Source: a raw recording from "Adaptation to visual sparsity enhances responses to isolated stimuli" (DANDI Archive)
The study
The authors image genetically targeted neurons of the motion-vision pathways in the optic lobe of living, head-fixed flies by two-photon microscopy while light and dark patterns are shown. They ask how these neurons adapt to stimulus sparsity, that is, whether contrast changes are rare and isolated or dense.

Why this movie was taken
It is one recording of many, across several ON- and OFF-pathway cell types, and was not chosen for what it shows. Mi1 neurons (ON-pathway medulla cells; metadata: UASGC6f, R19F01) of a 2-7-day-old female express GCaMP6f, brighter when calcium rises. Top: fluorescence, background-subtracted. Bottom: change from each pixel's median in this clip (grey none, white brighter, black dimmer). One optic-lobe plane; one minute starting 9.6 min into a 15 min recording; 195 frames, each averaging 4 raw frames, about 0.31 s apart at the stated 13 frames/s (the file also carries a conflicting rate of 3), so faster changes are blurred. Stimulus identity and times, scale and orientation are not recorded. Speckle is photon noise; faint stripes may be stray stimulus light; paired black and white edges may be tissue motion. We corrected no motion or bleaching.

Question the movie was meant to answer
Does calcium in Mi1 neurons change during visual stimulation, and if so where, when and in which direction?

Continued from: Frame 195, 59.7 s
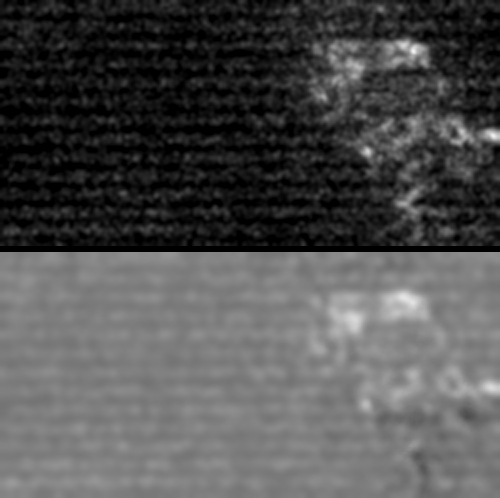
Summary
Mi1 neurons relay brightening from the lamina to T4 motion detectors. In other work, L1's glutamate, together with GABA, shapes the inhibition that brightening lifts (PMC6845231), so Mi1 depolarises and calcium enters.

Here GCaMP6f in Mi1 neurites rose and fell in about 30 irregular bouts, mostly 1 to 3 s apart. Bouts at 3.1, 3.7 and 4.9 s led into a sustained elevation from 6 to 15 s, which peaked at 13.2 s (arbor patch about 2.7 times its median) and collapsed by 15.1 s. A quiet spell followed to 22 s, broken by small bouts at 19.1 and 20.3 s. Later highs came near 24.3, 30.8, 33.5, 40.6, 46.8, 50.8, 53.8, 56.9 and 59.7 s, the one at 46.8 s confounded by brain movement. Most of the variation was shared by all regions, without any consistent leader. Local departures also occurred: the arbor's rim flared alone at 43.1 s, mesh-edge varicosities dominated at 53.5 s, and the arbor took over at 54.5 s. Columns driven at different times probably explain these.

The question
Yes for calcium, no for its link to the stimulus. Mi1 calcium very probably changed, both up and down, in mesh, arbor patch and branched neurite. The dimmest third of the clip averages to nearly the same sharp pattern of varicosities as the brightest third, at less than half the brightness. Defocus would have changed that pattern, so most of the swing is calcium; neurites look blurred in single dim frames mainly because little light remains. Good examples are the low at 15.4 to 18.5 s, the doubling at 38.2 to 38.5 s and the rise from 56.3 to 56.9 s. Movement does spoil some frames, notably 29.8 and 46.8 to 47.1 s, and depth may have changed at 9.2 to 10.5 s. Lows need not be below rest, because the median includes active periods. Stripe strength shows no correlation with the signal. Without stimulus times, visual drive and adaptation to sparsity remain untested.

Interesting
1. The arbor's rim can be active alone (42.8 to 43.4 s) and then again together with the mesh (44.0 s), and the lead passes from mesh to arbor at 54.5 s. They may belong to columns viewing different points, or to different layers. Confidence is moderate; map receptive fields with local flashes while imaging a volume.

2. The long elevation to 15 s outlasts any single bout. In other work a steady light step gives Mi1 a peak and then a plateau within 2 s (PMC6845231), so a run of light events, slow adaptation or arousal could build it. Confidence is low; repeat sparse and dense stimuli with recorded timing, and repeat in darkness.

3. The shared part of the signal could come from wide-field light or from behavioural state. Walking raises activity across much of the fly brain, even with the eyes covered, and includes an octopamine-related component linking the optic lobe (PMC10168698). Here the size of brain displacement did not follow brightness, which gives no support for a movement link. Confidence is low; film behaviour during imaging, and test with octopamine signalling blocked.

